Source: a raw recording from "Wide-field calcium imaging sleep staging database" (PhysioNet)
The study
A collection of widefield GCaMP calcium recordings from 12 mice, taken at 16.81 Hz and scored by the authors in 10 s epochs as wake, NREM sleep, REM sleep or artefact.

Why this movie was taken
It is one recording of many in a sleep-staging collection. This minute was picked to hold a change of state if there was one, not for what the images show, so it may be uneventful. The authors' scores are NREM for the three epochs from 0 to 30 s and REM for the three from 30 to 60 s. The single panel shows the whole dorsal cortex, front apparently up; outside the brain is black. Grey level reports the processed GCaMP signal: mid-grey is baseline, white +1.5%, black -1.5%, with one contrast for the whole movie. The whole-brain mean appears to have been removed, so shared slow waves are hidden and regions can look opposed. Single cells are not resolved. There are 504 frames over 60 s, each the mean of 2, enlarged 4-fold. Spatial scale, exact GCaMP line and region names are not given; no stimulus is mentioned.
Question the movie can be used to ask: how does the spatial pattern of cortical calcium signal vary over this minute, and does it differ between the scored states?

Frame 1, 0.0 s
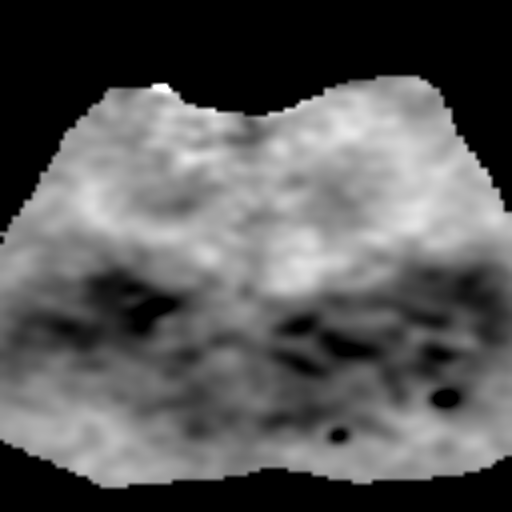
The system is the dorsal cortex of a living mouse, both hemispheres, with motor and somatosensory areas toward the front and sides and retrosplenial and visual areas behind. When cortical neurons fire, calcium enters and GCaMP fluoresces more; each point here pools many cells, probably excitatory neurons with much of the signal from their superficial dendrites and axons. From other work, NREM cortex alternates between depolarised up states and silent down states, driven by recurrent cortical and thalamocortical circuits and often travelling as slow waves. In REM, cholinergic drive suppresses that alternation, and activity becomes more regionally specific. The recording, scored NREM until 30 s and REM after, lets us ask whether the spatial pattern changes too.

Now, in scored NREM, the cortex is split front to back: frontal and central territories sit above baseline while a band across posterior cortex, probably parietal, retrosplenial and visual areas, sits well below it in both hemispheres. The rough bilateral match fits populations coupled through the callosum and shared thalamic input. With the whole-brain mean removed, the posterior band is only less active than the rest, not necessarily silent. Its streaky, vessel-like patches and two sharp round spots may partly reflect blood absorption or surface flaws rather than neurons.

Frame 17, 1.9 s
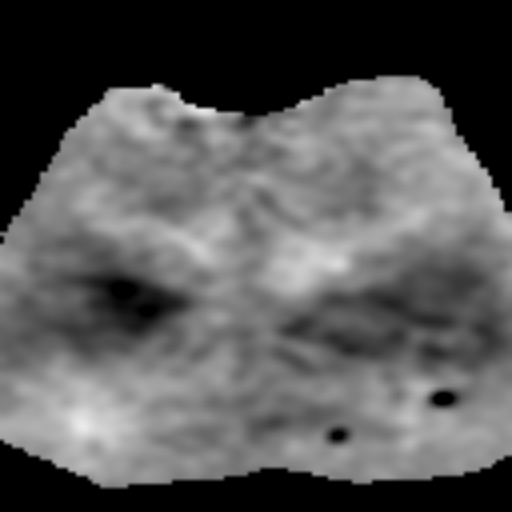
The cortex holds its front-to-back imbalance for about 1.7 s, fluctuating in strength, and then quickly relaxes it. Between 1.7 and 1.9 s frontal areas lose all their excess (about +0.55% to baseline), the posterior band beside the round spots becomes shallower (about -0.9 to -0.6%), and medial visual cortex in the opposite hemisphere edges above baseline. Probable retrosplenial cortex at the posterior midline was only slightly low and does not change. A deep trough, still below -1%, remains in the parietal cortex of the hemisphere without the round spots, so the two sides match less well than before.

The final shift takes only about 0.25 s, which fits frontal up-state firing ending, or posterior populations resuming theirs, better than a slow change in blood volume. But removing the whole-brain mean ties the two ends together: a posterior rise alone would make the front appear to fall. The longer-lasting imbalance outlasts a typical down state, so it may be a slower regional difference in excitability or residual haemodynamics. The two round spots stay put throughout, supporting surface flaws. All of this lies within scored NREM.

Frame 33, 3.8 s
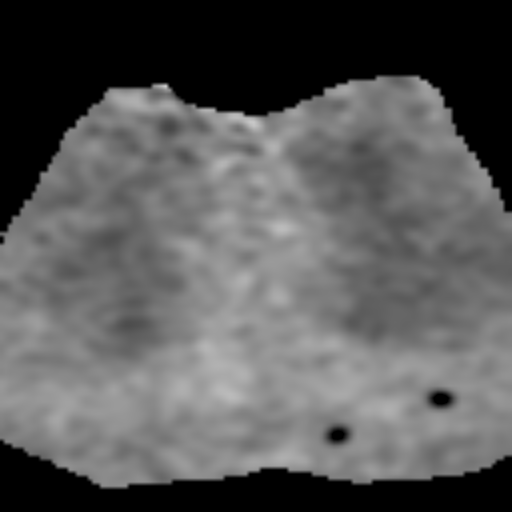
The cortex lets its parietal trough weaken, then briefly rebuilds it on both sides. The deep trough in the hemisphere without the round spots lasts until 2.6 s (about -1.3%) and has shrunk to about a third of that by 3.1 s. At 3.5 s both probable parietal areas are again well below baseline (about -1.0 and -0.7%), now better matched across the midline, while frontal and anterolateral areas sit modestly above it. By 3.8 s only a weak pattern is left, with the midline and posterior cortex slightly above the lateral territories.

Appearing and vanishing within about 0.3 s each way is too quick for blood volume alone. It fits a neuronal event, probably a down state deeper or differently timed in parietal cortex than in front, coordinated across hemispheres by callosal and thalamic input. The 3.5 s trough is also smoother than the earlier streaky one, making vessels a weaker explanation for it. Mean removal still hides whether parietal cells fell silent or frontal cells fired more. This is all scored NREM.

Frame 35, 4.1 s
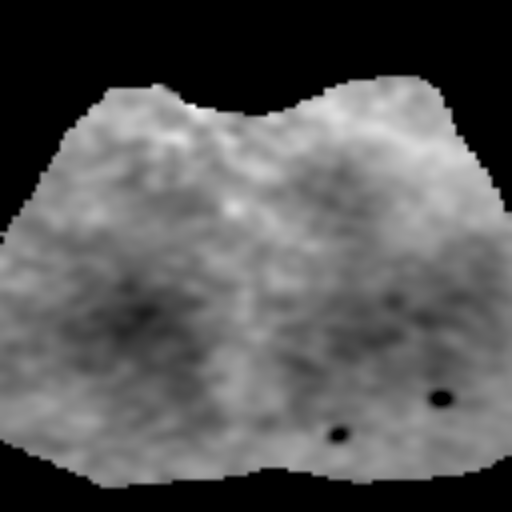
The cortex rebuilds its front-to-back imbalance, about 0.6 s after the 3.5 s trough. Frontal and anterolateral populations, most clearly in one hemisphere, climb from near baseline to well above it, while both probable parietal areas sink. The parietal trough deepens first on the side where it lingered earlier, by 3.9 s, and is matched more weakly across the midline at 4.1 s. That order could reflect callosal spread, but a lag of one or two frames is also compatible with unequal depth.

The recurrence fits delta-range up and down states with different timing in front and parietal cortex, although two troughs do not establish a rhythm. Probable retrosplenial cortex at the posterior midline stays near baseline, and a medial frontal patch, probably motor, stays low beside its rising neighbours. Mean removal lowers all regions equally, so a frontal rise alone cannot carve out these local differences. Scored NREM continues.

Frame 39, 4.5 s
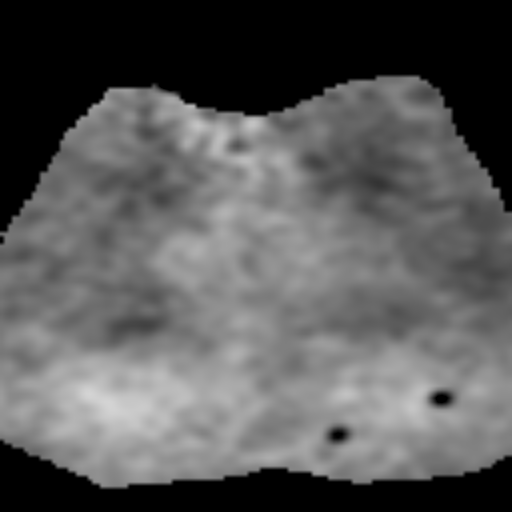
The cortex holds its imbalance until about 4.3 s, then largely reverses it within 0.2 s. Both parietal troughs are well matched by 4.2 s, and medial frontal cortex, probably motor, now dips on both sides. By 4.4 s the contrast is fading, and by 4.5 s anterolateral populations have fallen below baseline while far-posterior cortex, probably visual, has risen above it in both hemispheres, more strongly on the side of the deeper parietal trough.

This speed favours neuronal firing over blood volume. Posterior cells are probably entering an up state as frontal activity ends, with GCaMP's decay smoothing the fall. Mean removal could exaggerate the opposition, but an equal offset cannot explain why visual cortex brightens beside a shrinking parietal remnant, or why the medial frontal patches stay low as their lateral neighbours drop. The frames show a change of pattern without a continuous travelling front, so a front-to-back wave remains unproven. This is still scored NREM.

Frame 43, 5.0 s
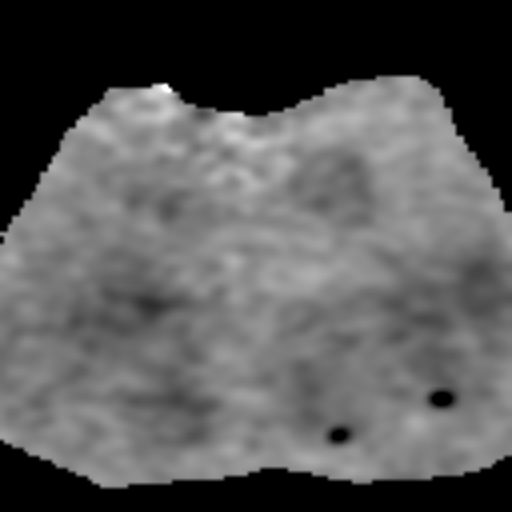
The cortex ends its visual-area excess and briefly deepens the parietal trough again. Probable visual populations stay above baseline to 4.7 s, while anterolateral areas remain low. By 4.8 s that contrast has largely gone, leaving paired territories beside the midline, probably somatosensory, slightly raised. At 4.9 s both parietal areas drop, unequally, and by 5.0 s they have partly recovered, as anterolateral cortex returns to about baseline and medial visual patches dip slightly.

The visual rise, only a few tenths of a second long, fits a short up state. Parietal troughs near 3.5, 4.2 and 4.9 s are now about 0.7 s apart, which strengthens the case for delta-range alternation, though three cycles remain a small sample. The last trough is brief and streaky, so aliased vascular pulsation or slight brain motion may contribute. The medial frontal patches shrink and fade separately from their neighbours, so mean removal alone cannot explain the pattern. Scored NREM continues.

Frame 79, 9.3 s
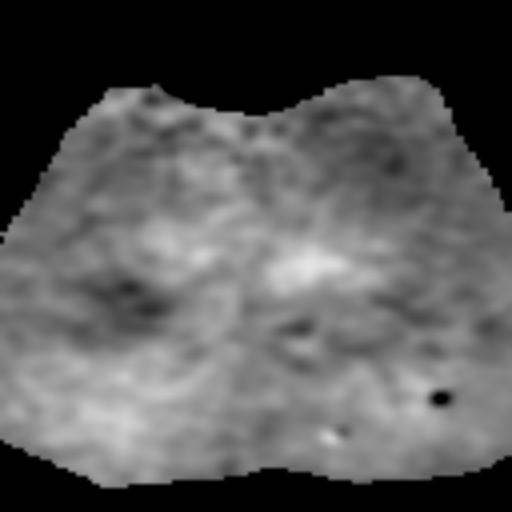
The cortex keeps swinging between two opposite arrangements. Visual populations rise as frontal and anterolateral ones fall at 5.5 s, again at 7.75 s and again at 9.3 to 9.4 s, each time for only 0.2 to 0.4 s. Between these, the front is raised and posterior cortex low, most strongly at 6.6 s, when the deficit lies over medial visual cortex (about -0.6%), and at 8.35 s, when frontal cortex beside the round spots reaches +0.9%. Both parietal areas stay below baseline through nearly all of this, the opposite side deeper (to -1.1% at 8.7 s), and paramedian somatosensory cortex stays raised.

The brief swings probably reflect up states that frontal and visual populations enter at different times. They repeat roughly at delta rate, with some beats missing or weak, so the alternation is real but not clock-like. The parietal deficit underlies the swings without reversing with them, which suggests a second, slower process there, neuronal or haemodynamic. Mean removal ties the two poles together, so their exact opposition should not be read as inhibition. One round spot loses its deep deficit in a single step at 7.6 to 7.7 s, which fits a local surface or optical change, not neurons. Scored NREM continues.

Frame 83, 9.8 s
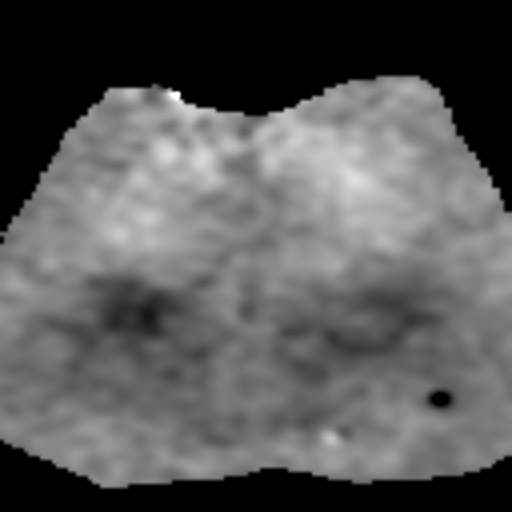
The cortex reverses its balance in about 0.3 s, by exchange between two ends, not by a visible wave. At 9.3 to 9.4 s visual and paramedian somatosensory populations are raised and frontal cortex is well below baseline, to -0.55% on the side with the round spots. Visual cortex passes the midpoint of its fall at about 9.5 s, anterolateral cortex the midpoint of its rise at about 9.5 s and frontal cortex at about 9.6 s, in both hemispheres, all within one frame interval of 0.12 s. By 9.8 s frontal and anterolateral areas are at +0.4 to +0.7%, and the parietal trough is paired and extends into medial visual cortex. Paramedian cortex fades in step with them, or slightly later.

Probably an up state ends behind as frontal cells enter theirs, but the opposition is partly made by mean removal. Anterolateral cortex passes baseline first because frontal cortex starts lower, which can look like a forward march; the timing does not show one. A fast wave crossing cortex within a frame, or staggered thalamic drive of a few tens of milliseconds, would be hidden here. The parietal trough persists through the swing and only deepens with it, so it is partly a separate, slower feature. Scored NREM continues.

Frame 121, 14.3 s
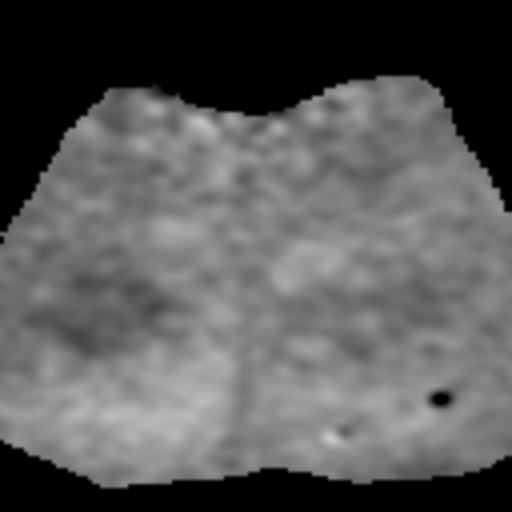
The cortex holds the front-high, parietal-low state to about 10.6 s, with frontal cortex at +0.6 to +0.9%, then lets visual cortex rise under it. Lateral visual populations in the hemisphere without the round spots climb from below baseline at 10.5 s to +0.6% at 11.0 s while the front is still raised, then fall back by 11.3 s, leaving one paramedian, probably somatosensory, area raised. Frontal cortex has dropped to about +0.2% by then. Far-lateral visual areas rise on both sides at 12.0 s; contrast is low at 12.8 s, and anterolateral cortex is modestly raised at 13.6 s. By 14.3 s visual cortex is raised again, more in that same hemisphere and up to the midline, with the parietal trough surviving there.

The one-sided excess suggests that callosal coupling does not always equalise the hemispheres, and probably reflects an up state that is larger or earlier on one side. The 11.0 s rise also shows that visual and frontal cortex need not alternate strictly, so mean removal does not dictate the whole pattern. Weak contrast need not mean weak firing, because activity shared by all regions is removed, and the streaks at 11.3 s may include motion. Parietal cortex remains the commonest low site, so scored NREM keeps its preferred layout while its strength and symmetry vary.

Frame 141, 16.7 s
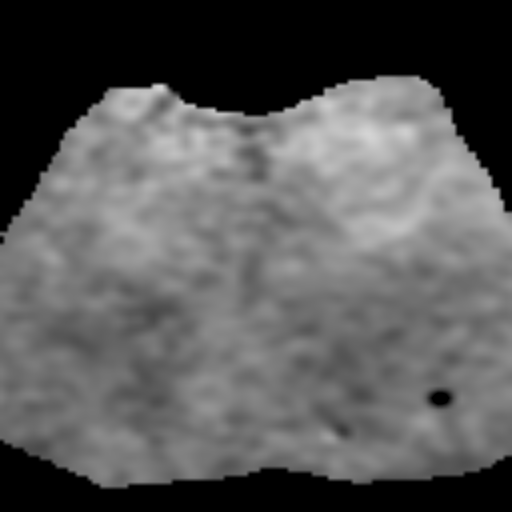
The cortex rebuilds its front-to-back imbalance, reverses it briefly at 15.7 s, and rebuilds it in a different form. At 14.7 s the probable parietal area opposite the round spots drops below -1%, with a weaker drop on the other side, while anterolateral and paramedian somatosensory populations rise. This trough flickers, shallow at 14.8 s and deep again at 14.9 s, and has largely faded by 15.1 s. At 15.7 to 15.8 s visual populations rise in both hemispheres (about +0.3 to +0.4%) as frontal areas fall to baseline, and the pattern is nearly flat a moment later. By 16.1 s the front is raised again over a smooth, paired posterior deficit, which shallows but persists to 16.7 s.

The 15.7 s rise probably marks an up state in visual cortex while frontal populations are quiet, with the 16.1 s form its counterpart; both are smooth and too fast for blood volume. The earlier trough is different: its sharp, branching outline and frame-to-frame flicker point to pulsation, slight motion or vessels added to any parietal down state. Mean removal could exaggerate each opposition. Scored NREM thus contains a fast, smooth front-visual alternation and a sharper parietal feature.

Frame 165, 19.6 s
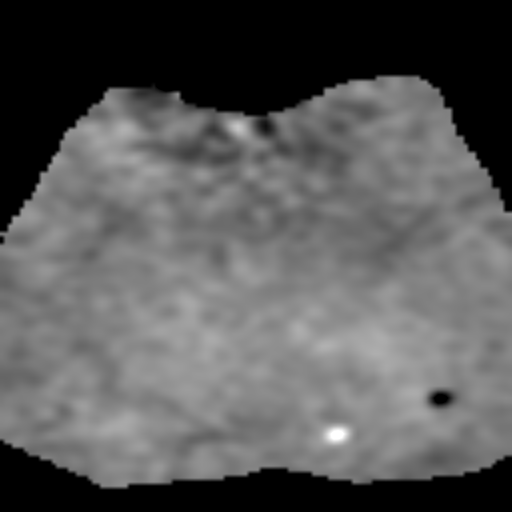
The cortex repeats its front-high, parietal-low state and then, by 19.6 s, weakly inverts it. The probable parietal area opposite the round spots drops at 17.2 s in sharp patches, with little change on the other side. By 17.7 s the deficit is broader and smoother, reaching medial visual cortex, while frontal populations rise, more in the hemisphere carrying the round spots. The pattern is nearly flat at 18.1 s and returns at 18.6 and 19.1 s. At 19.6 s frontal cortex is slightly low, and parietal and visual cortex slightly raised on both sides.

The smooth 17.7 s form fits a parietal down state, or a frontal up state that posterior cells do not join. The final inversion probably reflects posterior firing as frontal activity ends. It is also one of the first times the parietal patches rise above baseline, so their long deficit is weakening. Medial frontal ripples, strongest from 18.6 s, may be vascular or motion-related. One round spot turns fully bright between 17.5 and 17.8 s, an abrupt step like its first change, and stays so; a local change at a surface feature is likelier than neuronal activity or slow drift. Scored NREM continues.

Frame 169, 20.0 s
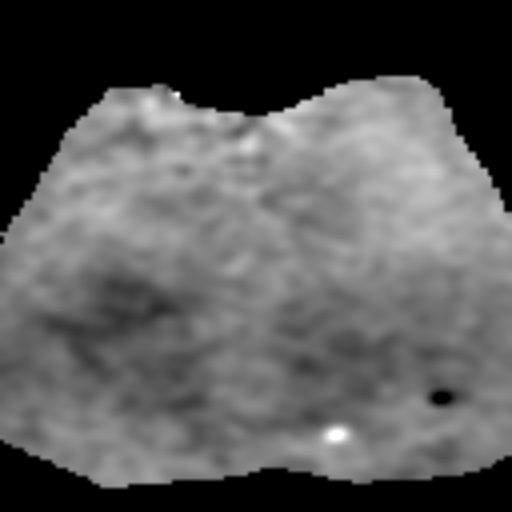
The cortex drops its weak inversion and rebuilds the front-high, parietal-low state, mostly between 19.8 and 19.9 s. A faint parietal dip at 19.7 s does not last, and the pattern is almost flat at 19.8 s. Both parietal areas then sink, more deeply in the hemisphere without the round spots, while frontal and anterolateral populations rise, most strongly in the other hemisphere. Far-posterior and retrosplenial cortex stay nearer baseline.

A step within about 0.1 s is fast for GCaMP, whose signal usually rises faster than it decays. Frontal cells are therefore probably entering an up state that parietal cells join weakly or late, with mean removal turning that lag into a trough; earlier notes leaned too readily on parietal down states. An equal offset cannot explain the hemispheric difference, though pulsation may sharpen the streaks at 20.0 s. Medial frontal ripples rearrange from frame to frame, supporting motion or vessels there. Scored NREM continues.

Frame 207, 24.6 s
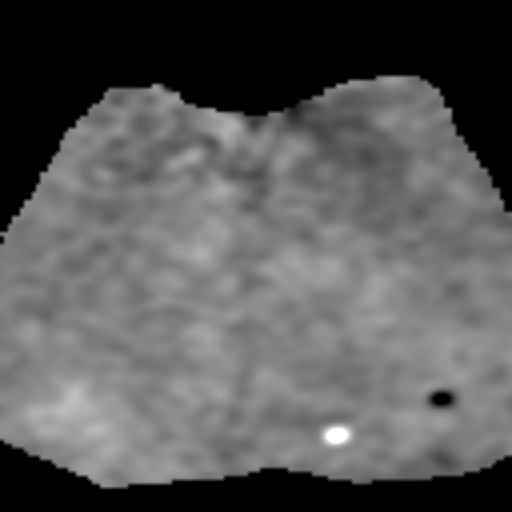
The cortex moves between two separable layouts, then nearly loses its contrast. The front-high state is strongest near 21.3 s, with frontal cortex at +0.75 to +1.1% over a broad deficit across parietal and medial visual cortex, and probable retrosplenial cortex nearer baseline. By 22.3 s the deficit has tightened onto both parietal areas, while lateral visual cortex in the hemisphere without the round spots swings from about -0.4 to +0.9% in 0.7 s and paramedian somatosensory cortex rises mainly in the other. This weakens by 23.0 s. At 23.9 s the deficit is smooth and paired over medial visual cortex, and by 24.6 s only a low frontal area and a visual excess remain, with the parietal patches back at baseline.

The visual rise probably reflects a local up state that parietal cells do not join, since mean removal cannot set neighbouring areas apart. The sharp trough returns to almost exactly the branching outline it had at the start, although 20 s have passed, so fixed vessels or fixed local gain shape it, and earlier notes gave them too little weight; the smooth medial visual deficit looks more neuronal. The parietal patches recover over about 2 s, slower than the frontal and visual swings. Scored NREM continues.

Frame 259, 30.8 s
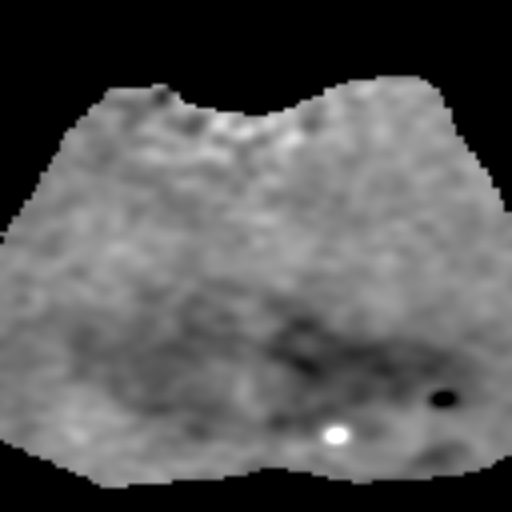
The cortex inverts its commonest NREM layout: the same paired patches that formed the parietal trough, in parietal or posterior somatosensory cortex, now rise. At 25.6 s medial visual cortex is still low, more so in the hemisphere without the round spots, as the patches cross baseline. By 25.9 s both reach about +0.5 to +0.7%, with frontal cortex low. They dip to baseline at 26.2 s, return at once, peak near 27.3 s at +0.6 to +0.9% and stay raised at varying strength to 29.7 s. By 30.8 s they are at baseline and a sharp trough appears behind them, nearer visual cortex and deeper beside the round spots.

The change comes about 4.5 s before the scored REM boundary, so it could be an early transition. In other mouse work, REM-like cortical maps become commoner in the 20 s before REM [PMC9653484], and spindle rate is highest in the last 25 s [PMC7567828]; frames 0.12 s apart cannot show spindles. Shared thalamic or callosal drive could explain the bilateral match. But the fine outline repeats the old trough with its sign reversed, so a slow blood-volume change imperfectly corrected at vessels, or fixed local gain, could contribute. The 30.8 s frame is again front-high, but its deficit is not simply the old trough returning.

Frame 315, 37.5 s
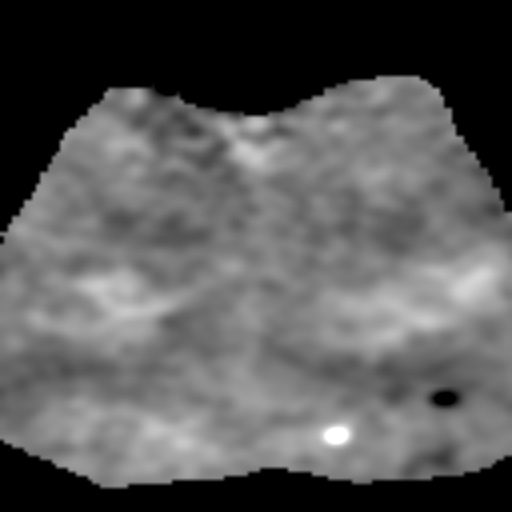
The cortex, now scored REM, keeps its paired lateral parietal or posterior somatosensory patches raised while the strip behind them and medial visual cortex stay low. After a lull near baseline around 31 s, the patches recover first beside the round spots, are at about +0.4% on both sides by 33.0 s, and stay above baseline in almost every frame to 37.5 s. Frontal cortex joins in brief bouts at 34.1 and 35.2 s, mainly beside the round spots (+0.6 to +0.7%), as the deficit deepens on both sides, but falls back by 36.4 s. By 37.5 s frontal-central territories are slightly low, the deficit has faded to a narrow band, and visual cortex is slightly raised.

This low zone lies behind the NREM parietal trough, whose patches are now the raised ones, so early REM is not simply the NREM layout continued. Patches that hardly vary while the front comes and goes suggest a separate population, perhaps sustained by thalamic input under REM's cholinergic tone; several steady seconds also fit slow blood-volume change, and the sharp left-over outline keeps that open. Visual cortex rises gradually, taking over a second to pass baseline. The curved edge across the midline at 35.2 s could be an areal border, a vessel or motion.

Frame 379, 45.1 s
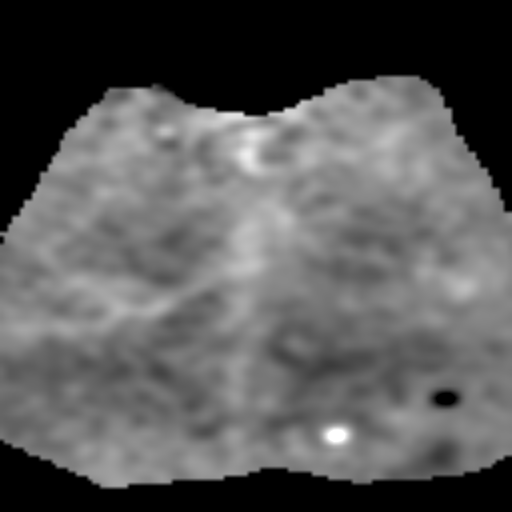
The cortex, in scored REM, turns posterior-high, then loses and partly regains that layout in steps. Medial visual cortex rises to +0.5 to +0.7% from 38.8 s and stays there to 41.5 s, with the paired lateral patches also raised and frontal cortex low. At 41.6 to 41.8 s visual cortex in the hemisphere without the round spots drops to baseline, the other side following over about half a second, and by 42.1 s the paired patches and frontal cortex are near baseline too. The patches rebuild to +0.5 and +0.9% by 43.8 s as anterolateral cortex, probably somatosensory, sinks to -0.6 to -0.8%. Within about 0.25 s of 44.1 s the front recovers and visual cortex falls below baseline, and at 45.1 s a broad posterior deficit lies beside a slightly raised midline.

In other widefield work, REM raises visual and retrosplenial activity while motor cortex is suppressed [PMC9653484], which fits the posterior-high phase, perhaps through cholinergic and thalamic drive. Mean removal may exaggerate the frontal drop but cannot create the focal patches. The two rapid steps look neuronal, and show that REM can still switch layout within a few hundred milliseconds after holding it for seconds, so neither low nor high posterior cortex was yet a stable REM signature. The thin midline streak may be venous.

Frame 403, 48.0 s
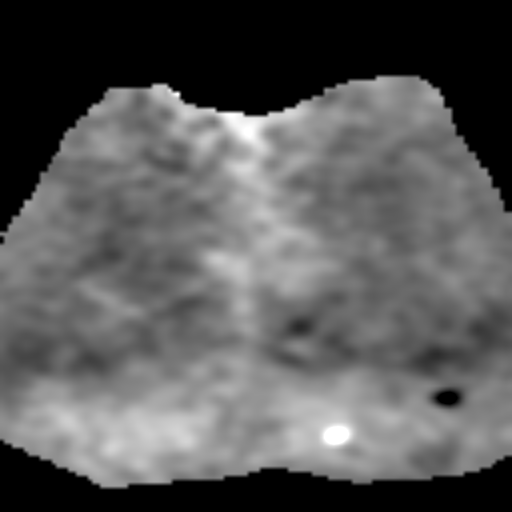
The cortex, in scored REM, hands its excess from the paired lateral parietal or posterior somatosensory areas to far-posterior, probably visual, cortex. The paired areas peak at 45.6 s, above dipping anterolateral cortex; medial frontal cortex is raised near 46.0 s. Medial visual cortex climbs steadily, from about -0.3% at 45.1 s through baseline near 46.1 s to +0.5% at 48.0 s in both hemispheres, while the paired peaks fade to slightly below baseline.

A low band separates the two zones throughout, so here one zone declines as the other grows, perhaps as thalamic drive shifts, and no wave is seen crossing between them. The visual climb lasts about 3 s without a step, far slower than the few-tenths-of-a-second visual rises in NREM. That fits gradually building excitation under REM's tonic cholinergic state, but it is also slow enough for blood volume, which in other mouse work rises strongly in both NREM and REM relative to waking [PMC7758068]. In one hemisphere the parietal peak keeps a sharp, forked outline until 47.5 s, so vessels probably shape it; the smoother patch opposite looks more neuronal.

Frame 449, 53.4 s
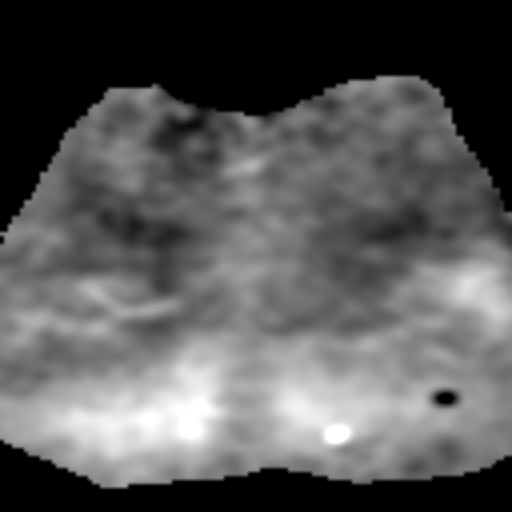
The cortex, in scored REM, moves from one posterior zone to two active together. Visual populations surge at 48.4 to 48.7 s, to about +1.3% in the hemisphere without the round spots and +0.9% in the other, then decline over about 3 s to +0.3% without reaching baseline. Meanwhile the lateral parietal or posterior somatosensory areas return, first beside the round spots at 50.7 s, where they reach +0.8% by 52.5 s, and more weakly on the other side. At 53.0 s frontal cortex beside the round spots briefly rises; by 53.3 s it has dropped with anterolateral cortex, and visual cortex has jumped from +0.3 to about +1.1% on both sides. The lateral patches remain raised.

This joint excess shows that the two zones need not alternate; they can rise independently or together, perhaps through partly shared thalamic and cholinergic drive. Both visual surges rise within about 0.3 s, fast enough for bursts of neuronal firing, and the first decays much more slowly, as a sustained or haemodynamic tail would. In other mice, occipital bursts in REM accompany pontine waves and eye movements [PMC9653484], neither recorded here. Mean removal may deepen the frontal drop, but cannot create two separate posterior peaks. The smooth lateral patch beside the round spots is probably neuronal; its forked counterpart again suggests vessels.

